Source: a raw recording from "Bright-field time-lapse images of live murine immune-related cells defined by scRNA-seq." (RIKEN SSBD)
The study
The depositors filmed single live mouse cells, then isolated each with an automated cell picker and profiled it by single-cell RNA sequencing, which gave its type. One set covers three cell lines (T cell, leukemia, hematopoietic progenitor); the other covers primary blood CD4+ T, CD8+ T and B cells.

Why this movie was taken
It is one of many single-cell recordings pairing label-free images with a sequencing-defined type. This cell was assigned to the leukemia line; the three lines were apparently imaged as a mixture (inferred from the file name). No treatment, stimulus or control is recorded; medium, temperature and substrate are unknown. Greyscale bright field, one focal plane, 20x objective, inverted microscope; brightness is optical contrast and depends on focus, not a reporter. 30 frames, 1 min apart, 0 to 29 min, none dropped or averaged. The field is a 32 x 32 µm crop, enlarged 4x to 0.08 µm per pixel, with fixed contrast. The crop appears re-centred on the cell in each frame (inferred), so travel across the dish cannot be read. The recording was not chosen for any event and may be uneventful.

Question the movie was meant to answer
No specific question is stated; what do this cell's shape, outline and internal texture look like over 29 min, and do they change?

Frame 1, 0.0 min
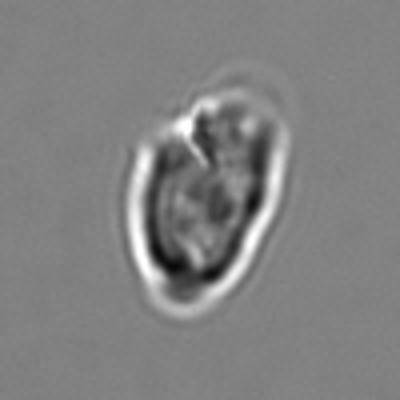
This is a single mouse leukemia-line cell, a blood-lineage cell that normally grows in suspension or loosely attached. A large nucleus usually fills most of such a cell, leaving a thin layer of cytoplasm with mitochondria and vesicles. Beneath the membrane, a cortex of actin and myosin sets the shape: even tension rounds the cell, while local actin assembly pushes out protrusions and a weak or detached patch of cortex lets pressure inflate a bleb. The recording asks how stable that shape and the internal texture are over 29 min in a cell whose identity comes from later sequencing.

The cell starts out polarised rather than round, about 18 µm long and 12 µm wide. Its flanks are smooth and sharply bounded, suggesting a taut cortex, whereas both ends differ. One end carries a broad lobe set off by a sharp cleft, probably a membrane fold or ruffle, with a very faint arc beyond it that could be a thin lamella or only a diffraction fringe. The narrower opposite end has a small, smooth, organelle-poor cap, perhaps a bleb or a trailing tail. Mottled contrast inside fits nucleus and organelles, but no nuclear border is clear. The intact outline suggests a living cell; one frame cannot show which end leads, or whether it is migrating.

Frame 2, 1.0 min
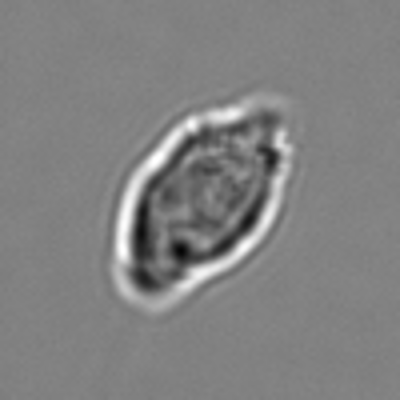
The cell is actively remodelling its surface, and fastest at the lobed end. Within one minute the deep cleft has gone, and the broad lobe has drawn in to a narrower, tapered tip with a small jagged notch on one side. Loss of the cleft this quickly fits a transient ruffle or fold, probably smoothed as actin beneath it disassembled and the cortex pulled the membrane taut. The faint arc beyond it has also gone, as expected if a thin lamella withdrew, though a focus change could do the same.

The body is slightly longer and slimmer, and its axis has tilted. Cortical contraction along the flanks could squeeze it this way, but rolling of a loosely attached cell is an alternative. The opposite cap persists behind a slight neck and now holds dark texture, so it looks less organelle-poor than I first suggested. A rounded, finely mottled central area is probably the nucleus, with a compact dark body, perhaps a vesicle or granule, near the neck.

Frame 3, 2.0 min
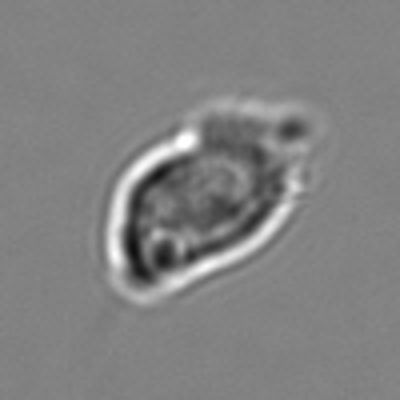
The cell is pushing out again at the end that drew in a minute ago, so that end alternates between retraction and protrusion. A broad, low-contrast apron about 9 µm wide and 3 µm deep now spreads there, with a small knob at one corner. Its weak, uneven edge suits a thin, actin-driven lamella or ruffle better than a smooth, pressure-inflated bleb, although part of it may be lifted out of focus. It begins abruptly at a sharp shoulder on one flank, so the cortex beside it probably stays taut while the end yields.

At the opposite end, the neck has smoothed away and the cap has merged into a short taper, as contraction at a cell rear could produce. Together these changes favour the apron end as the front, but travel cannot be read here. The compact dark body now has a pale surround and lies nearer the taper, consistent with a vesicle behind the probable nucleus, though focus also affects its look.

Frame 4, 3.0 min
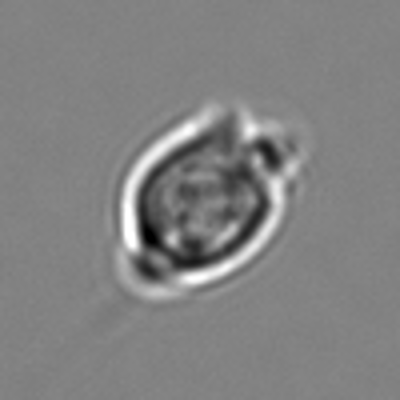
The cell has pulled most of its apron back within a minute, so this end is cycling between protrusion and retraction rather than advancing steadily. A short, blunt point remains, next to a compact knob about 3 µm across that is set off from the body by a cleft. The knob is probably the apron's corner drawn inward and folded as its actin disassembled and the cortex contracted, though a new small bleb or ruffle could look similar.

The main body is shorter and rounder, as expected if the cortex recoils when a protrusion collapses. At the opposite end the cap is distinct again behind a sharp inner boundary, so its merging at 2 min was temporary and weakens my case for rear contraction. A very faint streak beyond it might be a retraction fibre. The probable nucleus shows clearer dark spots, perhaps nucleoli or condensed chromatin, though focus could account for this. The compact dark body cannot be followed with confidence.

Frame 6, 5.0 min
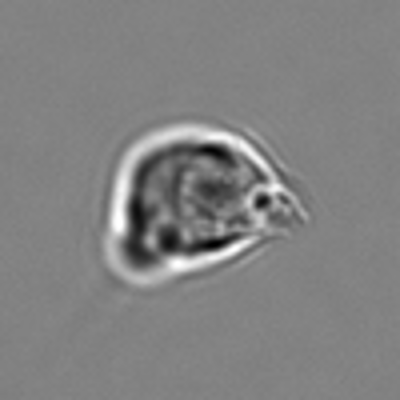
The cell is redirecting its protrusive end: it first reopened it, then confined it to one side. By 4 min the blunt point and knob had given way to a broad, ridged edge with jagged folds, best explained by actin-driven ruffling. By 5 min most of that edge has become smooth and rounded, and the surviving protrusion is a fine-edged, pointed flap on one flank. Probably the cortex tightened over the rest while actin assembly persisted there. The opposite cap stays in much the same direction, so the cell has bent its axis rather than simply rolled.

The cap flattened, then bulged again. The faint streak beyond it remains barely visible, strengthening the case for a retraction fibre at a rear tether. I can now follow a compact dark body near the cap, contrary to my last note, so it is probably a lasting organelle. A ringed body about 2 µm wide at the flap's base is new; it could be a vesicle closed off by ruffling, or a fold seen end-on.

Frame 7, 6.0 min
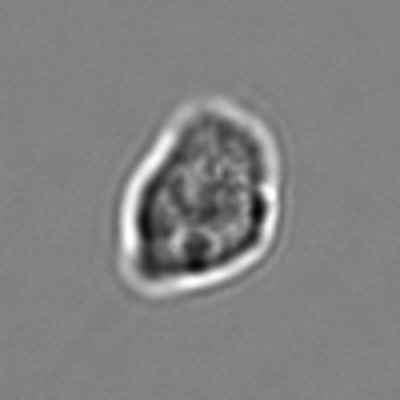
The cell has abandoned the pointed flap and shifted its protrusion to the neighbouring side, where at 5 min the edge was smooth and taut. A broad, rounded lobe now bulges there, about 8 µm across, with a softer rim than the sharply bounded flanks. Its smooth outline and the granular cytoplasm reaching into it suggest pressure-driven bulging through a locally weakened cortex, probably helped by contraction elsewhere; a thick actin-filled pseudopod is equally possible. The cap still lies in much the same direction, though flattened into a blunt corner, so the cell has again redirected one end rather than rolled as a whole.

Where the flap was, only a small bright notch beside a dark patch remains, marking the lobe's border, probably a leftover membrane fold. The ringed body is no longer distinct, which weakens my vesicle reading. A dark body with a pale surround, probably the same organelle as before, persists near the cap end but now sits closer to the middle of that side.

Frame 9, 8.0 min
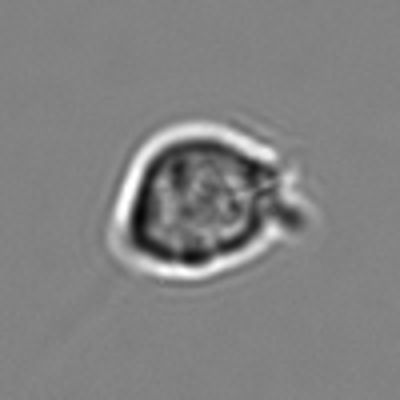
The cell has withdrawn the broad lobe and gathered its protrusive activity into a small site that swings toward the flank where the 5 min flap stood. By 7 min the lobe had flattened behind a taut edge, leaving a pointed corner with a faint tip opposite the cap. By 8 min that corner is gone, and a dark, blunt knob about 3 µm long projects further round that flank beside a ragged, pale edge. Fine creases converge at its base, suggesting gathered membrane, so a folded actin ruffle seems likelier than a smooth bleb. Reversal within two minutes fits the lobe being emptied by cortical contraction, whether pressure or actin made it.

The body is now nearly round, about 13 µm across, consistent with higher cortical tension. The cap sharpened, then flattened, but still points along the faint streak beyond it. That fits a rear held by a tether and argues against whole-cell rolling, although the streak's steady direction alone proves neither, since a fixed mark on the dish would behave the same way. The dark body remains on the same side, now against the margin without a clear pale surround.

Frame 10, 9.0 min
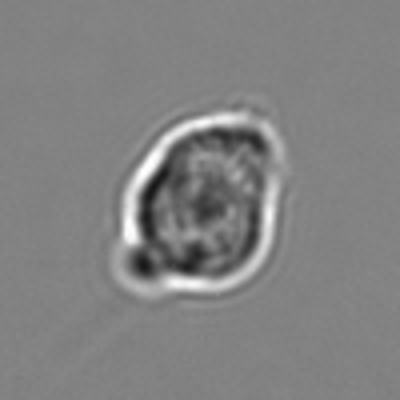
The cell has absorbed its side knob and re-elongated along the axis between the cap and the opposite end. Where the knob and its creases stood a minute ago, the flank is now smooth and sharply bounded. This fits a transient ruffle whose folded membrane was drawn back as the cortex tightened, rather than a lasting pseudopod.

The body now bulges directly opposite the cap, where a softer rim and a faint arc just outside suggest a weakly protruding edge, though the arc may be only diffraction. The near-round shape at 8 min was therefore a brief pause.

The cap has popped out again as a rounded knob about 3–4 µm across, pinched at its base. Contraction around the neck probably squeezed cytoplasm into it, as in a bleb or a small uropod-like tail; its dark centre could be an organelle or lensing by the round bulge. The faint streak still runs outward from it, reinforcing the tether reading. The dark body probably remains on the same side, slightly inside the margin.

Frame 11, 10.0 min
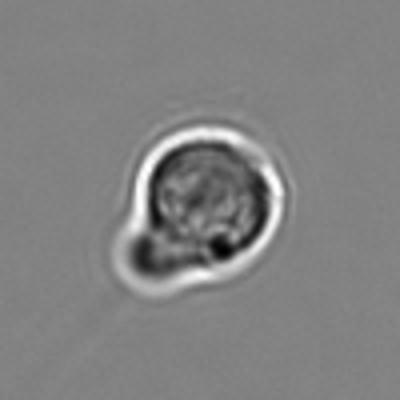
The cell has shifted its bulk toward the cap, which is now its main protrusion, while the bulge opposite has been withdrawn. The main body has tightened into a smooth sphere about 12 µm across, leaving only a short, paler stretch of rim near the former bulge. The small knob has become a lobe roughly 5–6 µm wide that joins the body through a broad neck. Cortical contraction around the body probably drove cytoplasm into this yielding end, with the stiffer nucleus staying in the round part.

The open neck and the texture reaching into the lobe make a small, isolated bleb less likely, but a growing bleb and a uropod-like tail both remain possible. The faint streak still runs outward from the lobe, so a tether may anchor it; this growth nonetheless shows that the cap end is not simply a passive, contracting rear.

The compact dark body is sharper and lies farther from the cap along the same side. It was probably displaced by the flow or by slight rotation, though focus could explain the sharpening.

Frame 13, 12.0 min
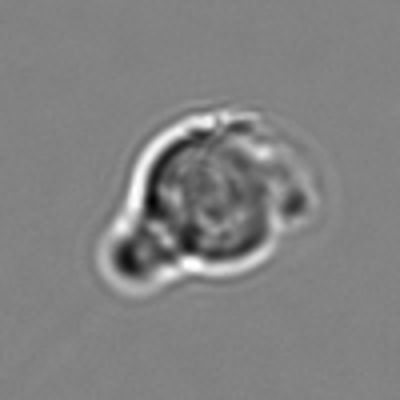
The cell has reversed its shift of bulk toward the cap and thrown out a new ruffling front on the opposite side. By 11 min the cap lobe had shrunk and the body had become angular, with a pointed, creased fold at one corner. By 12 min a ragged apron about 10 µm wide and 4 µm deep had spread from beside that corner around the end opposite the cap. Its pale, uneven edge and bright ridges fit actin-driven ruffling, and the dark knob at its far corner is probably folded or lifted membrane. The cap enlargement at 10 min was therefore brief, not a lasting switch of protrusive end.

The cap has also bulged again, now about 5–6 µm wide behind a clearer neck, making the cell nearly 19 µm long. Contraction around the neck probably separates it from the rounded, nucleus-containing body. The streak persists faintly, still consistent with a tether. The compact dark body is no longer traceable; a dark patch by the neck could be it or just shading.

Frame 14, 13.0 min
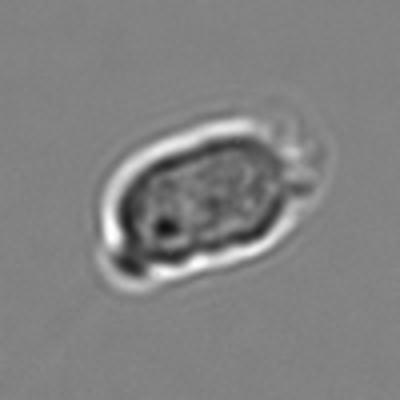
The cell has opened its constricted neck and drawn its body into a smooth cylinder about 14 µm long and 10 µm wide. The boundary between the sphere and the cap lobe has disappeared, and granular cytoplasm now extends almost to the cap end. Relaxation of the contractile neck probably let the lobe's contents merge with the body, while tension along the flanks squeezed it slimmer. This elongation also implies that the nucleus can deform or shift, though its border is unclear. Only a shallow cap about 4 µm wide remains at one corner, with the faint streak still running outward.

At the opposite end, the apron persists but is paler and more divided, with a dark strut-like fold across it. It probably thinned into a lamella with ruffles as the thicker cytoplasm withdrew, though defocus could also make it fainter. Gentle scalloping along one flank may be cortical wrinkling.

A compact dark body about 2 µm across is sharp again near the cap, making the dark patch by the neck at 12 min a plausible match for the same organelle.

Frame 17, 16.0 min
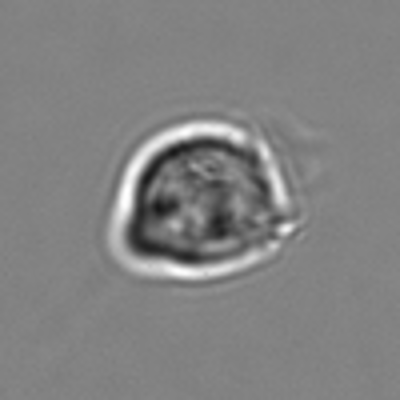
The cell has run another round of protrusion and collapse opposite the cap, while the cap end stays put. By 14 min the thin apron had given way to a tapered lobe filled with granular cytoplasm, so cytoplasm probably flowed into the space the lamella had opened. By 15 min the cell had emptied it and become a smooth oval, as cortical contraction would produce.

At 16 min the body is shorter and rounder, about 14 by 12 µm, with a straight, taut edge where the front had been. Beyond it lies a faint, irregular veil about 3 µm deep, better explained by a new thin lamella than by diffraction. Creased membrane gathers at one corner, probably a ruffle folding up.

The cap popped out again at 15 min, then flattened into a blunt corner. The streak keeps its direction, still supporting a tether. A compact dark body persists near the cap side, but a second dark patch now lies deeper, so my earlier tracking of one organelle may have mixed two.

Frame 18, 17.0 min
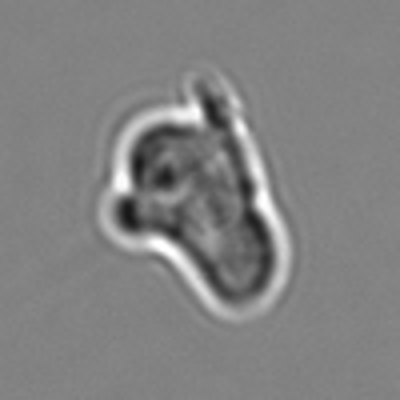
The cell has split its front into two protrusions on either side of the end opposite the cap, its largest shape change so far. The thin veil has gone, leaving a straight, taut edge with a shallow indentation. Where membrane was creasing at one corner, a smooth, rounded lobe about 6 µm wide has pushed out; at the other corner stands a dark finger about 4 µm long.

The lobe holds finely textured cytoplasm continuous with the body, and the body has narrowed. Contraction probably forced cytoplasm through a weak patch of cortex, making a bleb-like pseudopod, although actin-driven growth is possible. The slender finger is more likely a folded ruffle or narrow actin-rich projection.

The cap is again a pinched knob about 3 µm wide, facing much the same way, with the streak barely visible beyond it. The compact dark body near it now has a pale surround and probably persists, whereas the deeper patch is no longer distinct. A faint curved boundary near the waist might be the nuclear edge.

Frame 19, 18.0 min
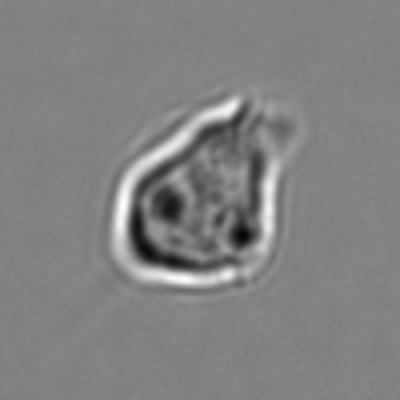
The cell has resolved its two-pronged front by withdrawing the large lobe within a minute, leaving a compact, angular body about 12 by 14 µm. The lobe's cytoplasm has returned to the body, probably because the cortex reformed and contracted around it. In other cells, a cortex reforms inside a bleb and pulls it back over about 1–2 min (PMC4632591), so this speed suits the bleb-like reading but does not exclude an actin-filled pseudopod.

Where the lobe stood, a very dark, round spot about 2 µm wide lies beside a ragged rim. It is probably gathered membrane, though a vesicle or an organelle carried back is possible. The finger has become a creased corner with a faint, uneven veil about 4 µm wide. Thin, ruffling lamella therefore seems to survive there, making a folded ruffle the likelier origin of the finger.

The cap has flattened into a blunt corner again, with the streak still faintly outside it. The dark body nearby persists, now broader with a clear pale surround; changed focus could contribute.

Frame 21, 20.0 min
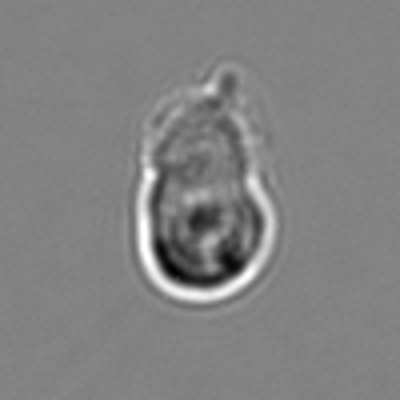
The cell has let go of its long-held rear position and turned the surviving ruffle site into a broad new front. At 19 min the corners, including the cap, tightened into a pear shape, leaving only a narrow, ragged patch at the veil end. As this happened, the rear edge drew in about 3.5 µm along the faint streak and the whole cell stepped 2–3 µm away from it. In neutrophils, rear retraction needs RhoA-driven myosin contraction (PMC3808352); the same process probably pulled the cap in here.

The streak stayed where it was on the dish and still reaches toward the cell across the ground just uncovered. It is therefore fixed to the substrate: a retraction fibre stuck down at its far end fits, and a mark on the dish is not excluded.

By 20 min the ragged patch had become a lobe about 8 µm wide and 6 µm long, and the cell is nearly 19 µm long. Texture fills the lobe, while its weak, doubled rim and 2 µm tip knob suggest actin-driven ruffles around it. A waist marks where taut cortex gives way to the softer front; without visible chromosome separation, I would not read it as division. The dark spot left by the old lobe persists near the margin, favouring an inclusion over a brief fold. The other dark body now lies centrally, perhaps through internal flow or rolling.

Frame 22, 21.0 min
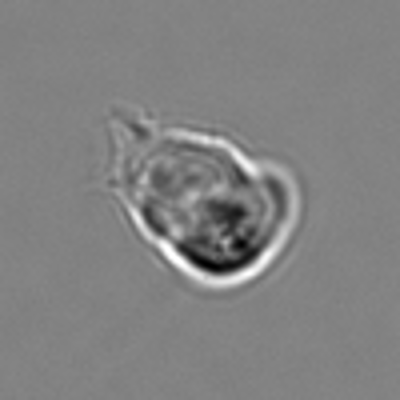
The cell has swung its front about 60° and begun to shift across the dish toward it. The broad front lobe has collapsed, and a thin veil stretched between two points, one with a dark, strut-like fold, now reaches about 4 µm beyond the flank that stood there a minute ago; the body has followed by roughly 3 µm. The veil's concave edge suggests membrane held at the points while pulling back between them.

On the opposite side of the rounded rear, a smooth bulge about 7 µm wide and 2 µm deep has appeared, with an even rim, few organelles and an inner arc. Its outer edge lies close to where the cell's margin already was, so the membrane has not clearly pushed outward. More probably the body and its cortex drew away toward the new front, leaving loosely held membrane behind as a bleb; the inner arc would then be the withdrawn cortex, with pressure filling the gap.

The two dark bodies shifted only slightly within the cell and kept their arrangement in the rear, so redirection of the front explains more than whole-cell rolling.

A rounded, spotted area about 7 µm wide behind the veil could be the nucleus. If so, the 20 min lobe may have held part of it, not just cytoplasm as I assumed.

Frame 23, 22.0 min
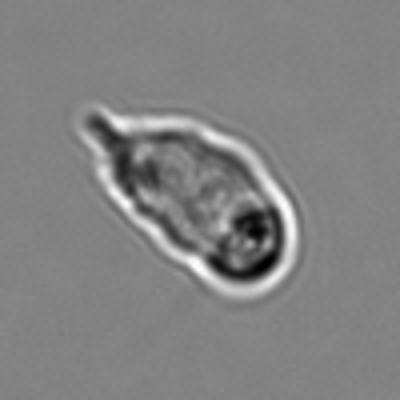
The cell has kept moving toward its new front, stretching into its most slender shape so far, about 20 µm long including the front finger and 11 µm wide. The front end now lies 4–5 µm beyond the edge of the previous veil, while the rear has drawn in by about 2 µm, so the whole cell has shifted by roughly 3 µm. The veil is gone, and one dark, blunt finger about 3–4 µm long stands near the point that carried the strut-like fold. Because this finger has advanced over new ground, it is more likely part of an active leading protrusion than a remnant of retraction, although its membrane may have been gathered from the veil.

At the opposite end, the bulge and its inner arc have merged into a smooth, sharply edged dome. Membrane and cortex have probably rejoined as contraction pulled the rear forward, and the dark bodies now cluster close to this end. Gentle scallops along the flanks suggest uneven cortical contraction squeezing the body, although the thicker, more even rim also points to a focus change.

The rounded, spotted area is no longer distinct. The paler, mottled middle may be a stretched nucleus, but its border cannot be traced, so that identification remains a guess.

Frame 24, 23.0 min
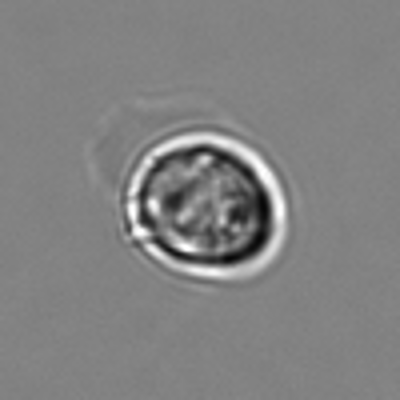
The cell has collapsed from its stretched form into a nearly round body about 12 µm across, leaving a broad, clear lamella in front of it. The blunt finger is gone. On the same side, a very faint fan about 11–12 µm wide reaches about 4 µm beyond the body. Its outer edge does not run parallel to the body margin, which rules against simple diffraction. Its low contrast and lack of granules suggest a flat membrane sheet rather than an inflated bleb.

The fan lies almost entirely on ground that the elongated front covered a minute ago, and its edge follows the old outline to within about 1 µm. The sheet therefore need not have grown outward. Probably the front had spread and stuck to the dish, and cortical contraction then drew the nucleus and organelles back by about 2 µm into a thicker mound, leaving thin membrane behind; some fresh actin assembly at its edge is possible.

A bright crease with small dark folds at one side of the fan's base is probably gathered membrane. One dark body persists toward the rear but is fainter; a dark patch nearer the front could be another organelle or altered focus.

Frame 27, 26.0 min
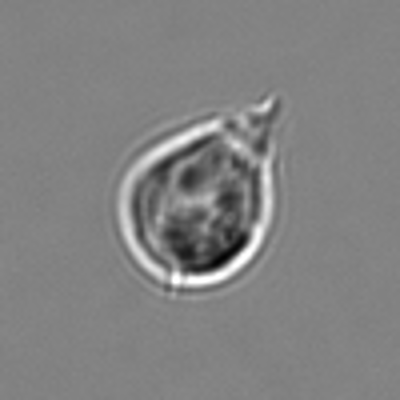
The cell has dismantled its front, rounded up completely and then built a new protrusion on almost the opposite side. By 24 min the wide lamella had gone, and a forked finger about 3 µm long stood at the crease beside its old base. The sheet probably folded into this finger as its actin disassembled, so the crease was a site of continuing remodelling rather than only slack membrane.

At 25 min the cell is a nearly smooth sphere about 12 µm across, as even cortical tension would produce, with only a small nick on the far side. The faint streak is still visible in the same place on the dish, although the cell no longer has a cap there. Near the nick, a pointed, ruffled cone about 5 µm long has emerged by 26 min, drawing the body into a teardrop. Its ragged folds favour actin-driven ruffling over a bleb.

The body has meanwhile shifted by 1–2 µm, mostly to one side and not toward the cone, so the cone does not yet act as a working front. It may be a failed protrusion, and rolling while round is also possible because the dark bodies cannot be matched. A pinched notch opposite the cone may be a rear fold. A faint inner contour could be the nuclear edge, or a fringe from the rim.

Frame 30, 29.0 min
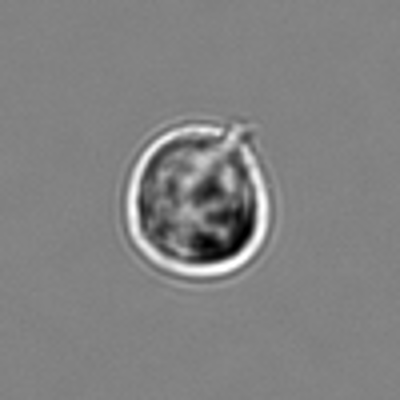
The cell ends still remodelling its surface without a lasting front, but it has changed place. By 27 min the cone had been withdrawn, and a branched, ragged fringe about 6 µm wide had opened on nearly the opposite side. Its fine spikes suggest actin-rich ruffles, and the body moved about 3 µm toward them within that minute, so this was briefly a working front. At the rear, a smooth, soft-rimmed bulge overlapping the margin could be a bleb. The 26 min cone was therefore a brief excursion, not a stable polarity reversal.

By 28 min the cell had rounded up, probably as cortical contraction gathered both protrusions, and had shifted a further 3 µm in another direction. Its net displacement since 19 min is now 11–12 µm, back along the line of the faint streak, so it has come to lie over ground that was once behind its cap.

At 29 min it is a compact body about 11–12 µm across, with one stubby projection about 2 µm long. A pale streak continues from this over the cell, probably a membrane fold across its surface or an infolding. The smaller outline probably means a taller, rounder cell rather than lost volume.

The intact outline and repeated protrusion support viability throughout, with no visible division. Changing internal texture still leaves the nucleus and individual organelles uncertain, and rolling cannot be excluded.

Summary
This leukemia-line cell kept its outline intact while repeatedly rebuilding its surface. Its shape probably reflects a balance between actin assembly, which pushes out thin lamellae and ruffles, and actomyosin contraction, which tightens the cortex, draws protrusions back and drives cytoplasm into weaker patches.

It started polarised, about 18 by 12 µm, with a lobed end and an opposite cap. Until about 20 min, protrusions arose opposite or beside that cap: an apron at 2 min, a broad lobe at 6 min, a ragged apron at 12–13 min, two prongs at 17 min and a large lobe at 20 min. Most collapsed within one to three minutes. They produced almost no progress: judged against the faint background, which probably belongs to the dish, the cap end stayed within a few micrometres of one place from about 3 to 18 min.

At 19 min the cap was drawn in and the rear edge retracted by about 3.5 µm. The cell then swung its front by about 60°, advanced roughly 3 µm per minute at 21 and 22 min, pulled back at 23 min leaving a flat membrane sheet behind, and rounded up at 25 min. Through further short steps it ended 11–12 µm from its 19 min position, on the side where the cap had pointed, compact and about 11–12 µm across with one stubby projection.

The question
The movie answers the shape and outline part clearly. The cell alternates between elongated (0, 13, 22 min), lobed (6, 17, 20 min) and nearly round (8, 25, 29 min) forms. Its taut margins are smooth and sharp, whereas protruding margins are softer or ragged, with thin sheets at 13 and 23 min.

It answers the texture part only partly. The interior looks finely mottled at 6 and 13 min but has coarse, dark patches at 20 and 29 min. Cell thickness, rotation and focus could all cause this, so neither the nuclear border nor a single organelle can be followed throughout. Three other leukemia-line cells of the same set also ruffle and change shape from minute to minute, and two carry a knobbed rear opposite a ruffling front, whereas one T-line cell stayed much rounder. That is too few cells to define a type.

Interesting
1. The cell barely moved while its cap persisted, and travelled only after the cap was drawn in. The cap may be a uropod-like rear that both fixed the axis and held the cell in place. In T cells, losing the stable uropod and front by microtubule disruption brings blebbing and less persistent migration (PMC2808253). Confidence is moderate for the timing, low for the cause, which rests on one event. Imaging actin, myosin and a rear marker, with and without myosin inhibition, would test it.

2. A faint streak beyond the cap stayed on one line of the dish, most clearly from 8 to 25 min, even after the cap had gone and the cell had moved. It is thus fixed to the substrate. A retraction fibre is the best guess, because another leukemia-line cell trailed a similar streak behind its knobbed rear while it crossed tens of micrometres; a mark on the dish is less likely but possible. Confidence is moderate. A membrane dye or interference reflection imaging would show whether it is membrane and attached.

3. The final round cell covers about 30% less area than at the start (roughly 170 to 120 µm²), with coarser texture. Loss of adhesion, stronger contraction or early mitotic rounding could explain this; I favour a taller shape over lost volume, with moderate confidence. Longer three-dimensional imaging with a DNA dye would separate these.

